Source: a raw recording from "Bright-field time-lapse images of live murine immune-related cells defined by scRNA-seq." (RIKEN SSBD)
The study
The depositors filmed single live mouse cells, then isolated each with an automated cell picker and profiled it by single-cell RNA sequencing, which gave its type. One set covers three cell lines (T cell, leukemia, hematopoietic progenitor); the other covers primary blood CD4+ T, CD8+ T and B cells.

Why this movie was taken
It is one of many recordings pairing a cell's appearance over time with its sequencing-defined type; it was not chosen for a particular event. This cell was typed as hematopoietic progenitor line; the three lines were apparently imaged as a mixture (inferred from the file name). No treatment, stimulus or control is recorded; medium, temperature and substrate are unknown. Single panel, greyscale transmitted light, Nikon Ti2-E, 20x objective, one focal plane, no fluorescent marker; brightness is optical contrast and depends on focus. 30 frames, 1 min apart, 0 to 29 min. The field is 32 x 32 µm, enlarged 4x to 0.08 µm per pixel with fixed contrast; no frames dropped or averaged. The crop appears re-centred on the cell in each frame (inferred), so travel across the dish cannot be read.

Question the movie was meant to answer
The record states none for this movie; a neutral one is, what do the cell's outline, size and internal texture look like over 29 min, and do they change?

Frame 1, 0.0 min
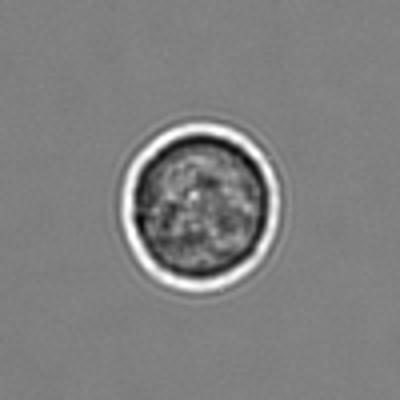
A single mouse cell from a hematopoietic progenitor line rests here, typed only afterwards by its transcriptome. Progenitors of this kind normally grow in suspension and divide often. They have a large nucleus surrounded by a thin rim of cytoplasm packed with ribosomes, mitochondria and small vesicles. An actomyosin cortex beneath the membrane sets the shape: even tension rounds the cell, while local weakening or actin assembly would let blebs or protrusions form. The recording asks whether outline, size and texture hold steady over half an hour, with no known stimulus.

At the start the cell is rounded and apparently intact, about 11–12 µm across and slightly taller than wide, with a smooth, continuous edge and no bleb, pseudopod, uropod or cleavage furrow. That fits a weakly adherent cell under fairly uniform cortical tension, although one focal plane cannot show its contact with the dish. The interior is finely mottled, with a small refractile spot near the centre that is probably a granule, vesicle or lipid droplet. No nuclear boundary can be made out, so cell-cycle stage is open: interphase is likely, but a rounded early mitotic cell cannot be excluded. Nothing suggests the shrinkage or fragmentation of apoptosis.

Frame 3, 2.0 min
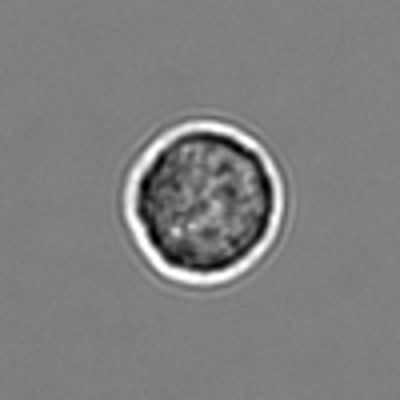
The cell keeps its overall size and rounded form while its cortex and cytoplasm stay mobile on a scale of a minute. The edge, smooth at first, shows a small local irregularity at 1 min, and by 2 min it is faintly angular, with shallow flattenings and slight corners around much of the perimeter. Small, shifting differences in actomyosin tension, or slight membrane ruffling, would probably do this. No corner has grown into a bleb or protrusion, and the cell has not polarised.

Inside, the mottling is rearranged from minute to minute. The central refractile spot is no longer distinct at 1 min, and by 2 min two bright spots lie off-centre, near one side. These could be granules or vesicles carried by motors or cytoplasmic stirring, but a loosely attached cell could also roll, or organelles could pass through the focal plane, so the same granule cannot be traced. This turnover fits a living cell, with no sign of division or death.

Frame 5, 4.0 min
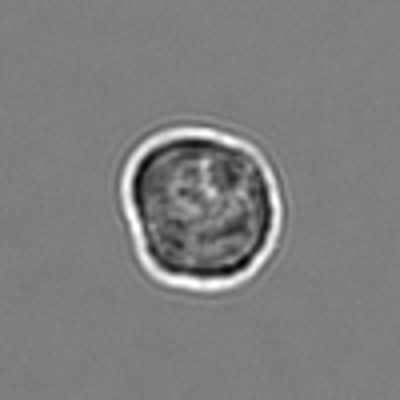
The cell's cortex now deforms on a larger scale, and most of this change comes in the last minute. At 3 min the cell is still nearly round, with one flank flattened. By 4 min that flank is drawn in, a second shallow dent lies across the cell, and the margin between them bulges in broad, low lobes, so the cell is slightly longer in that oblique direction (about 1.1 times its shortest width). Projected area rises by about 5–6% in this minute, which a change in tilt, height or focus could produce, so this is better read as redistribution of shape than as swelling. Uneven actomyosin contraction, pulling in some patches while cytoplasm pushes out softer ones, would probably do this. A loosely attached cell turning to show a different profile could contribute.

The lobes are too broad and shallow for typical blebs. The dents lie about a third of a turn apart rather than squarely opposite, and the lengthening is slight, which argues against a cleavage furrow. No stable front or rear has formed.

The two bright spots fade by 3 min, and at 4 min a short bright streak lies elsewhere, amid coarser dark patches. Organelles may be shifting with the cortex, but rotation or a focus change would look similar.

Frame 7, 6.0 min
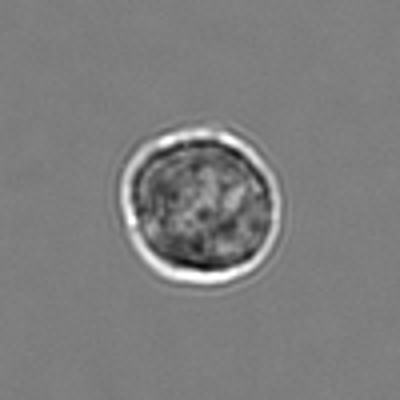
The cell's cortex relaxes back toward a rounded shape, so the deformation of the previous minutes is reversible rather than the first step of polarisation or division. At 5 min the cell is still angular: the drawn-in flank persists, and broad flattened sides meet at blunt corners. By 6 min that indentation has largely gone, leaving a smoother, slightly broad outline with only faint facets. Local actomyosin contraction that builds and eases within a minute or two would probably do this, as tension evens out and cytoplasm refills the indented side. Rolling to a rounder profile remains possible.

The profile becomes 0.7–0.9 µm shorter and about 0.3 µm narrower at 6 min, a loss of about 7% in projected area within a minute. The edge contrast weakens at the same moment, so a change in focus, tilt or cell height could explain this without any loss of volume.

The cytoplasm looks finely mottled at 5 min, then shows coarser light and dark patches at 6 min. Organelle movement or a different optical section could produce that, and no nucleus or chromosome plate can be identified.

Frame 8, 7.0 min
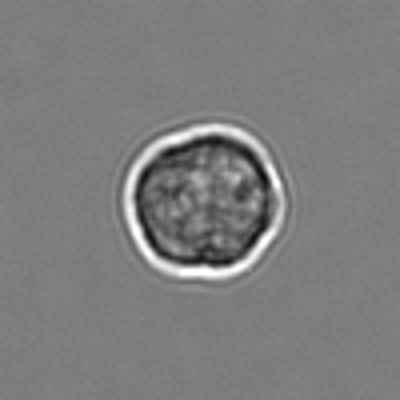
The cortex deforms again within a minute of rounding up, and one flank now pushes out a low, smooth bulge, about 4 µm wide and no more than 1 µm high. The bulge looks evenly grey and free of granules, and a dark line runs across its base where the cell margin would otherwise continue. That is what a small bleb would look like: the membrane lifts off a weakened or detached patch of cortex, and pressure fills it with clear cytosol that organelles have not entered. A broad ruffle, or another part of a tilted cell seen in projection, remains possible.

Two other places draw in: a shallow dip and, roughly across the cell, a small notch. The cell has not elongated and its overall size is unchanged, so this is more probably patchy contraction than a cleavage furrow. Contraction there could raise the pressure that drives the bulge.

The mottling looks finer and the margin darker, which a focus change could also produce.

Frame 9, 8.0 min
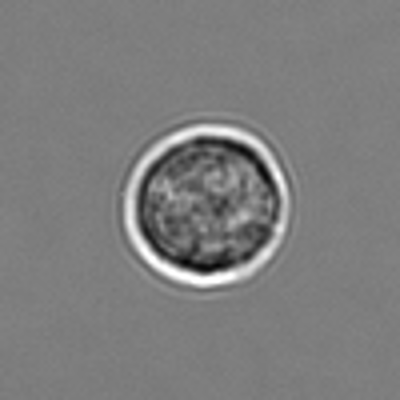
The cell's cortex evens out again within a minute, and the low bulge no longer stands out from the body. The dark line across its base is gone, and mottled cytoplasm now reaches a nearly continuous margin on that flank. The full width across the cell has not shrunk, so the bulge was more probably absorbed than pulled back: in other blebbing cells, cortex can reassemble under the bleb membrane while the old cortex at its base breaks down, letting organelles in. Rolling of the cell could hide the bulge equally well.

The shallow dip and the notch have also filled out, which weakens the case for a furrow further. One small kink remains near the former bulge, with a darker patch of cytoplasm inside it, perhaps a remaining contracted spot or fold.

The profile is up to about 0.5 µm taller, but the broader edge halo suggests a focus shift, so this is not evidence of swelling. The mottling is rearranged again, with no recognisable nucleus.

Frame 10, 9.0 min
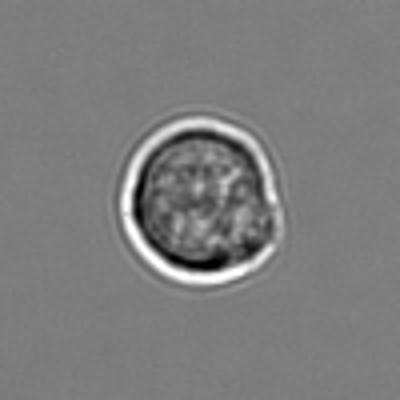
The cell's cortex deforms again within a minute, and a low lobe about 4 µm wide now stands out beside the kink left at 8 min, close to the earlier bulge. A repeat in this region suggests a persistently weak or active patch of cortex, although rolling prevents firm matching of sites.

Unlike the clear bulge at 7 min, this lobe contains mottled cytoplasm up to its edge, so it is either an older bleb that organelles have entered or a broad cytoplasmic protrusion. Its faint margin probably means the cell is thinner or less steeply curved there, but a different tilt would look similar.

The cell's full width hardly changes: the lobe moves out by about 0.4 µm while the flank next to it draws in by about 0.6 µm. Contraction there, pushing cytoplasm into the softer patch, could account for much of the asymmetry. The opposite side stays smoothly rounded, with no matching indentation, so this is not a cleavage furrow, and one frame does not establish a lasting front.

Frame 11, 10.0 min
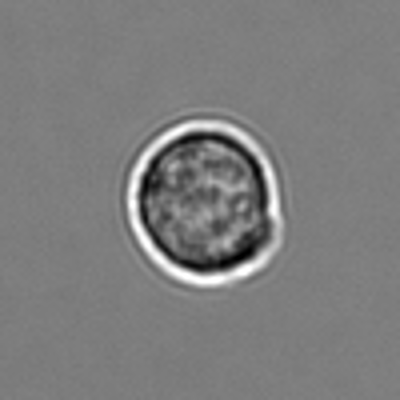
The cell's cortex keeps drawing in beside the lobe, while the lobe itself retreats only slightly. The lobe persists for a second frame but narrows from about 4 to 3 µm: the flank at its kinked end moves inward by about 0.5 µm, against only about 0.2 µm at the lobe's tip. The cell becomes about 0.6–0.7 µm narrower, with its height nearly unchanged. Continued local actomyosin contraction would probably do this, perhaps with the first stage of retraction; in other blebbing cells a bleb expands in 10–30 s, then a cortex reforms inside it and retracts it over 1–2 min (PMC4632591). Part of the internal pattern can be matched to the previous minute after a turn of about 20°, so slight turning may also have carried the kink along the margin.

The lobe's interior is now darker and less mottled, and its edge is sharper. Organelles may have been squeezed back into the body, or the margin may have steepened, though focus also affects this contrast.

A bright spot with a dark ring beside the lobe is probably a vesicle or granule. The cell has neither elongated nor built a leading edge, so lasting polarity is still not shown.

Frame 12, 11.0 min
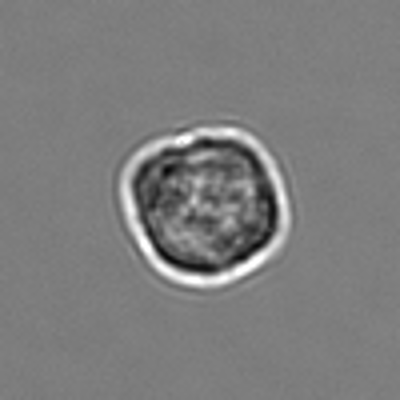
The cell's cortex shifts its activity to a second site. A broad, low shoulder now swells on the flank roughly opposite the old lobe, bounded on one side by a fresh notch. The cytoplasm just beneath it is greyer and less mottled, and dark patches lie inward of it, roughly where the earlier margin ran. A new bleb pushed out beside a contracting patch would probably look like this, though rolling could bring the old lobe around to this side.

The old lobe has lost its kink and merged into a smooth, blunt corner. The cell is about 1 µm wider along that axis and slightly shorter, so absorption into the body now fits better than the retraction suggested at 10 min. A change of tilt or some flattening could also widen the profile, so swelling is not shown.

Activity on opposite flanks weakens the idea of one persistently weak patch and argues against a stable front. The single notch has no clear partner, so nothing indicates a cleavage furrow.

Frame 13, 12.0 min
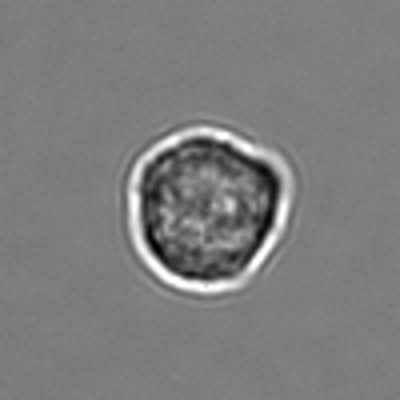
The cell's cortex has evened out where the shoulder stood, and a new blunt corner, about 3-4 µm wide, projects about a third of the way around the cell from it. The shoulder and its notch have flattened into a rounded margin with mottled cytoplasm close beneath it, so that bulge lasted no more than a minute or two. Beside the corner, one side dips inward and the other is nearly straight. Tension pulling in those sides while cytoplasm fills the patch between them would probably do this. The corner has no clear cap or dark line across its base, so it resembles a broad protrusion more than a fresh bleb.

Turning is a serious alternative: the blunt corner seen at 11 min and its straight neighbour could have rotated together by roughly an eighth of a turn, leaving only the dip as new. The internal pattern gives no support either way, because it cannot be matched across this minute.

The cell is about 0.5 µm narrower and similarly taller, which suggests redistribution or tilt rather than a volume change. The dip is unpaired, and no elongation or lasting front has appeared.

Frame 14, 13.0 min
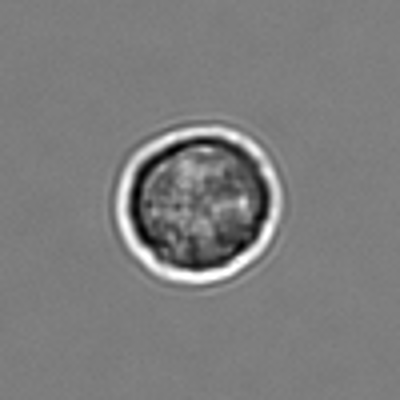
The cell's cortex relaxes to a nearly round outline again: the blunt corner and the dip beside it are both gone within a minute, and the straight side below them has curved outward. Tension evening out, with cytoplasm drawn back from the corner, would probably do this. Simple turning in the plane of the dish cannot explain it, because no comparable corner reappears elsewhere, but rolling out of that plane could hide it. Only a slight kink near the old corner and a shallow dent on the far side remain, and they do not form a furrow.

The cell is about 0.7 µm shorter with its width unchanged. The dark rim inside the margin is thicker and more even, so a steeper edge or a focus shift may contribute, and volume loss is not shown.

A bright spot, probably a granule or vesicle, now lies about 2 µm nearer the margin if it is the one seen at 12 min. Transport or rolling could move it. No nucleus or chromosome plate is recognisable.

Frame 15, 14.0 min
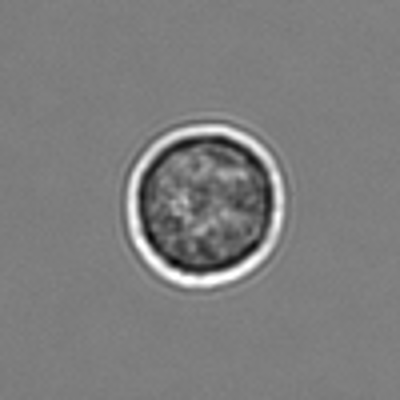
The cell's cortex evens out further, leaving its roundest and smoothest outline since the active shape changes began. The kink and the dent still present at 13 min have filled out, and only a faint nick and slight facets remain. Contraction has probably become more uniform around the cell, letting surface tension and internal pressure restore a near-circular profile. This rounded state has now lasted two frames, which may be a pause in cortical activity, although rolling could hide a bulge above or below the focal plane.

The cell is roughly half a micrometre narrower and similarly taller, so its projected area hardly changes; this fits redistribution or tilt, not volume loss. Rounding before mitosis is not supported, since no chromosome plate appears and the cell has been round before.

The bright spot near the margin is gone, and softer, diffuse patches lie elsewhere. A granule may have moved or left focus; the thinner dark rim suggests that focus or edge steepness also changed.

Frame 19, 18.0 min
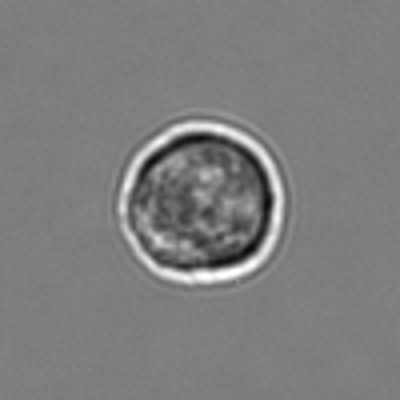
The brief pause in cortical activity ends, and one flank builds and then loses the most sharply lobed outline so far. At 15 min that flank is already slightly flattened, and by 16 min its straight sides meet at a blunt corner, although the cell is still nearly round. Most of the change comes in the next minute: at 17 min a lobe about 5 µm wide stands roughly 1.3–1.5 µm above the line joining a deep notch and a shallower dip. The lobe's tip is only about 0.4 µm beyond the margin of 14 min, and the notch and dip have moved in by a similar amount, so local contraction carves the lobe out at least as much as cytoplasm pushes it outward. The internal pattern matches well from 16 to 17 min, which makes large rolling unlikely and favours a real shape change. The lobe is mottled throughout, so organelles lie within it. A lower neighbouring bulge has a bright line across its base, as a young bleb might.

By 18 min the dip has filled out by about 0.7 µm, and both bulges have merged into a broad, rounded flank with granular cytoplasm close to its edge. The cell is about 0.7 µm wider than at 14 min, favouring absorption over withdrawal, though tilt could contribute. The opposite side stays smooth throughout, which suggests a transient bias of cortical activity to one flank, but no lasting front or cleavage furrow.

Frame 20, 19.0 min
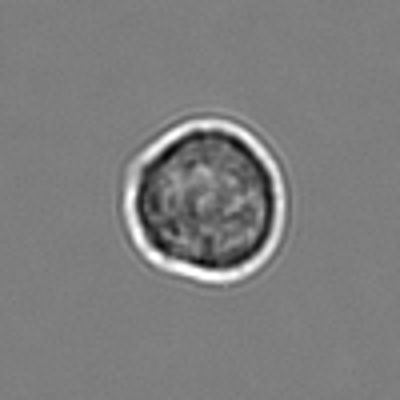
The cell's cortex appears to tighten around the flank that bulged at 17 min, turning its broad curve into straighter sides that meet at a blunt corner. The cell narrows by about 0.5 µm with its height nearly unchanged, giving back most of the width gained by 18 min. Renewed actomyosin contraction, drawing cytoplasm back into the body, would probably do this, so the bulge may have been withdrawn in two steps rather than simply absorbed, as the 18 min note favoured. Tilt or rolling could also narrow the profile.

The margin is paler at the corner, where the cell may be thinner or less steeply curved, but no separate lobe or clear cap marks a new bleb. A shallow dip nearby has no partner across the cell, so a cleavage furrow remains unlikely.

The bright granular patches beneath this flank give way to a more continuous dark rim and finer mottling. Organelles may have moved inward as the edge steepened, though a focus change would look similar.

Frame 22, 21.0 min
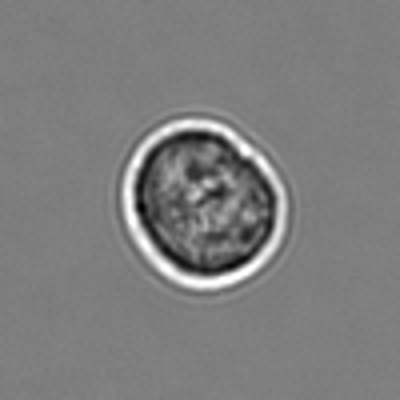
The cell's cortex first sharpens the blunt corner and then, in the last minute, lets it go and draws the cell into the most elongated outline so far. At 20 min the tightening seen at 19 min has continued: the corner stands about 0.35 µm further out, and the side below it has drawn in by about 0.4 µm. By 21 min the corner has rounded off. Across the cell a small, sharp notch borders a straightened side that ends in a new blunt corner, while the flank facing the notch remains long and flattened. The cell is therefore squeezed between two sides, about 0.3 µm narrower across them and about 0.3 µm longer at right angles, roughly 1.13–1.15 times as long as wide. A local patch of actomyosin contracting at the notch while tension persists on the facing flank would probably do this. A half-turn within a minute could carry the old dip and corner across, but the flank that stays flattened argues against it.

Activity on both sides further weakens the idea of a lasting front. Only one side is indented, so the slight elongation does not make a cleavage furrow. Projected area rises by about 4%, which slight flattening or a focus change could explain without swelling.

The cytoplasm also becomes coarser, with paired bright spots near the centre, probably granules or vesicles brought into focus or moved.

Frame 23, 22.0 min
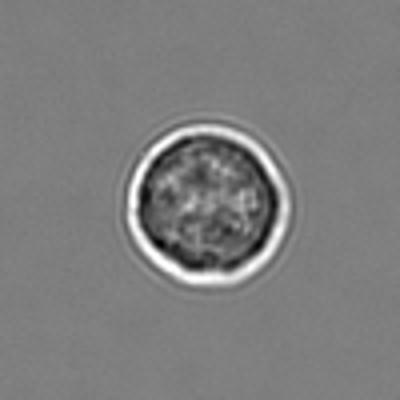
The cell's cortex releases its contraction at the notch within a minute, and the elongated cell returns to a nearly round outline while a different part of the margin flattens. The long axis shortens by about 0.6–0.7 µm and the squeezed axis widens by about 0.3 µm. The notch has filled out, and the straight side beside it now curves gently, though a softened trace of the blunt corner remains in place. That persistence argues against simple turning in the plane of the dish. Roughly a third of the way around the cell, a small flat facet has formed between two blunt corners. Locally raised actomyosin tension would probably do this, although a low bulge seen in projection or rolling remains possible.

The dark rim is interrupted at the facet, with a small dark-ringed body about 1.5 µm across just inside it, perhaps a vesicle or membrane fold.

Projected area falls by about 5%, back to its value before the elongation, so no sustained growth is shown; tilt, cell height or focus could account for the change. The paired bright spots have given way to softer patches, and neither a lasting front nor a furrow has appeared.

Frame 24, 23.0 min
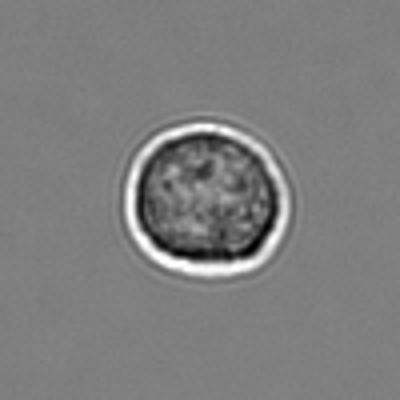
The cell's cortex keeps tightening along the flank that flattened at 22 min, turning the small facet into a broad, gently curved side about 6 µm wide. The cell shortens by 0.5–0.6 µm across this flank and widens by only 0.1–0.2 µm, so its projected area hardly changes. Sustained actomyosin contraction there, pushing cytoplasm sideways, would probably do this.

Two dark patches in the far half of the cell keep nearly the same relative positions as at 22 min, and the internal pattern as a whole matches after a turn of about 10°. Large rolling is therefore unlikely over this minute and a real shape change is favoured, though slight tilt remains possible.

The dark rim interrupted at the facet is now thick and continuous, and the small ringed body has vanished. The margin may have steepened as organelles moved inward, or focus may have shifted. The opposite flank stays convex, so neither a cleavage furrow nor a leading edge is forming.

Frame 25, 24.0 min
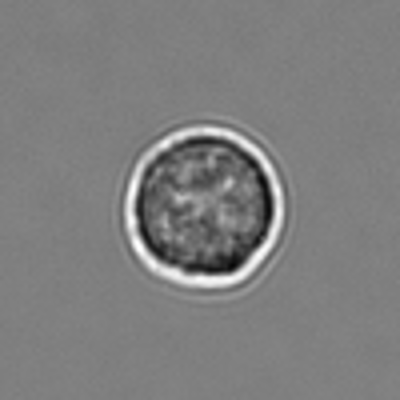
The cell's cortex lets go of the broad side it had tightened through 23 min, and the cell returns to one of its roundest outlines. The flattened flank moves outward again, lengthening the cell by about 0.6–0.7 µm across it while the width falls by about 0.4 µm, so the projected area hardly changes. The blunt corner at one end of that flank persists close to its old place, and beside it the margin runs nearly straight for about 4 µm as an oblique facet. Actomyosin tension probably eased along the first side, letting cytoplasm flow back, while some contraction remained or rose at the facet.

The internal pattern can be partly matched to 23 min after a turn of about 20°. That turn runs opposite to the direction that would carry the flat side to the facet's position, so turning alone does not explain the new shape, although the match is modest.

The dark material packed inside the corner could be crowded cytoplasm or a steep edge. The opposite flank remains convex, so this is another brief, local contraction easing rather than a furrow.

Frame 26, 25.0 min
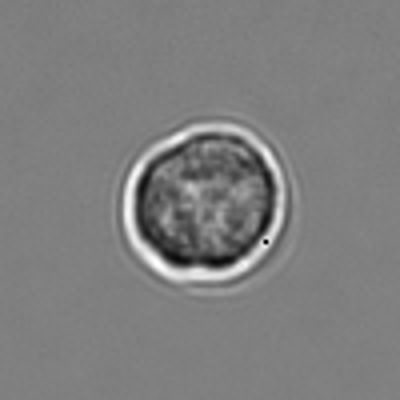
The cell's cortex eases at the oblique facet and contracts at two other places. The facet now curves outward into the neighbouring margin, blunting the corner beside it. A straight, slightly indented stretch, at most about 4 µm long, has formed on the far flank, which had stayed convex until now. Near the old corner, the slight step in the margin at 24 min appears to have become a small nick between two low, dark-rimmed lobes. Local actomyosin contraction, displacing cytoplasm into softer neighbouring patches, would probably do this.

A dark patch and two bright ones keep roughly similar relative positions. If they are the same structures, the cell has not rolled far and these are mostly real shape changes, although the brightest spot on one side has gone.

The nearly round cell becomes mildly oval, about 1.1 times as long as wide: it draws in by about 0.3 µm across the straight flank and lengthens by a similar amount along it. The indentation and nick are not directly opposite each other and both are shallow, so they do not look like a cleavage furrow. Projected area changes by less than 2%, so a volume change is not shown.

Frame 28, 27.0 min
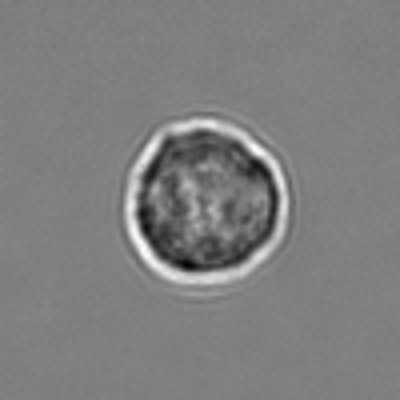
The cell's cortex evens out and then contracts in several places at once, each step taking about a minute. By 26 min the indented flank and the nick have both filled out, leaving a smooth but still slightly oval outline, so those contractions were again short-lived. By 27 min the oval has gone and the outline is faceted instead: one flank is straight and ends in a sharp corner, a shallow dip with dark cytoplasm beneath it has formed elsewhere, and a short facet lies roughly across from the straight flank. Between the corner and dip, the margin forms a broad, low cap with a paler rim. Contraction on both sides, pushing cytoplasm into a softer patch, would probably do this.

The mottling can be partly matched from 26 to 27 min after a turn of about 15°, which makes large rolling less likely in that minute, though tilt could still change the profile.

The straight flank and facet are nearly opposite, but neither is deeply indented and the cell is less elongated than before, so a furrow remains unlikely. The profile is about 0.5 µm taller than at 26 min; its dimmer halo suggests a focus or tilt change, so swelling is not shown.

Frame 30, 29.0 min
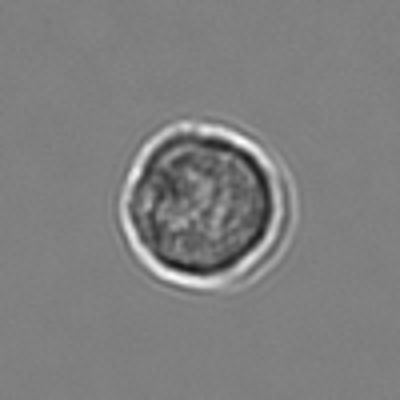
The cell's cortex reshapes the whole body and then may push out one more broad bulge. By 28 min the straight flank and sharp corner have eased to a small nick, and the cell is about 0.5 µm narrower and similarly taller. Tension along both sides could cause this, but with no opposed notches it is not furrowing, and the cell is nearly round again by 29 min.

At 29 min one flank shows a low crescent about 6 µm long and up to 2 µm deep. A dark line at its base resembles old cortex beneath a fresh bleb, with cytoplasmic structures already inside it. The reading is weak, because a faint bright arc lies outside the opposite flank in the same frame, about 1.3 µm beyond the margin. A second, fainter image of the cell displaced by about 1.4 µm, as a small jolt during the exposure might leave, would account for the arc and for part of the crescent's dark line, though not clearly all of it. A fold or rolling also remains possible. The arc is therefore probably optical, not a lamella.

Over 29 min the cell remains intact and about the same size while its cortex and texture keep changing. No lasting polarity, division or death appears; cell-cycle stage and cause remain unresolved.

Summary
A cell typed as a hematopoietic progenitor line stays rounded, intact and about 11–12 µm across for 29 min, while its margin reshapes almost every minute. An actomyosin cortex probably sets this behaviour: local contraction flattens or notches the edge, internal pressure pushes cytoplasm into softer patches, and evening tension restores the round shape. Smooth at 0 min, the cell becomes faintly angular by 2 min and clearly dented at 4 min. A low, clear, bleb-like bulge appears at 7 min and is gone by 8 min. Lobes or shoulders follow at 9–12 min, then a rounder pause at 13–16 min. The most distinct lobe, carved out at 17 min between a notch and a dip, extends only about 0.4 µm beyond the earlier margin and merges into the body by 18 min. At 21 min the cell is briefly at its most elongated, about 1.13–1.15 times as long as wide. It is nearly round again at 22 and 24 min, while notches and facets keep moving between flanks through 27 min. A crescent resembling a bleb ends the movie, but an optical doubling may contribute to it. No lasting front, division or death is seen.

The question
The movie answers the neutral question partly. Outline clearly changes: the cell is smooth at 0 min, bears a bulge at 7 min, is round at 14 min, lobed at 17 min, elongated at 21 min, round at 24 min and faceted at 27 min. Projected size shows no sustained trend over the whole movie: area varies by about 2.5% around its mean and 8–9% between extremes, while height and width each range over about 1.3–1.5 µm, often in opposite directions. Area rises by about 7% from 23 to 27 min as edge contrast fades, so focus could explain it. Volume is not measured. Texture stays finely granular. Its pattern can be partly matched across about a third of the one-minute intervals, usually after a small turn, including 16–17 and 22–23 min; large rolling is unlikely then. In the other intervals organelle movement, rolling and focus cannot be separated, and no nucleus is resolved. Three other cells of this line in the same dataset are more irregular: angular and lobed, elongated with a pointed end, or carrying a lasting protrusion. This cell's round form is therefore not a signature of its type, and mechanism is not established by an unlabelled movie.

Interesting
1. Bulges usually form and disappear within one to three minutes, on changing flanks. This could mean blebbing cycles without stable polarity; in other cells a bleb expands in 10–30 s and retracts over 1–2 min (PMC4632591), so one frame per minute would miss most expansions. Confidence is moderate that the shape changes are real, low that they are blebs. Test with membrane and F-actin markers, 3D imaging every few seconds and myosin inhibition.

2. The cell alternates between activity and rounding, notably at 14–16, 22 and 24 min. Contractility might rise and fall across the whole cell, or the pauses may be chance. Confidence is low. Test with longer recordings of many cells, outline-variation analysis and calcium or RhoA reporters.

3. At 29 min, a crescent with a dark inner line coincides with a bright arc outside the opposite flank. The arc lies about 1.3 µm out, where the cell's ordinary outer fringe lies, and weaker one-sided fringes appear at 24–25 min. A faint image displaced by about 1.4 µm would explain the arc and part of the dark line, so a thin protrusion is not favoured and the crescent may be only partly real. Confidence is moderate for the arc, low for the crescent. Test with a membrane dye, shorter exposures, a focal series and recording beyond 29 min.

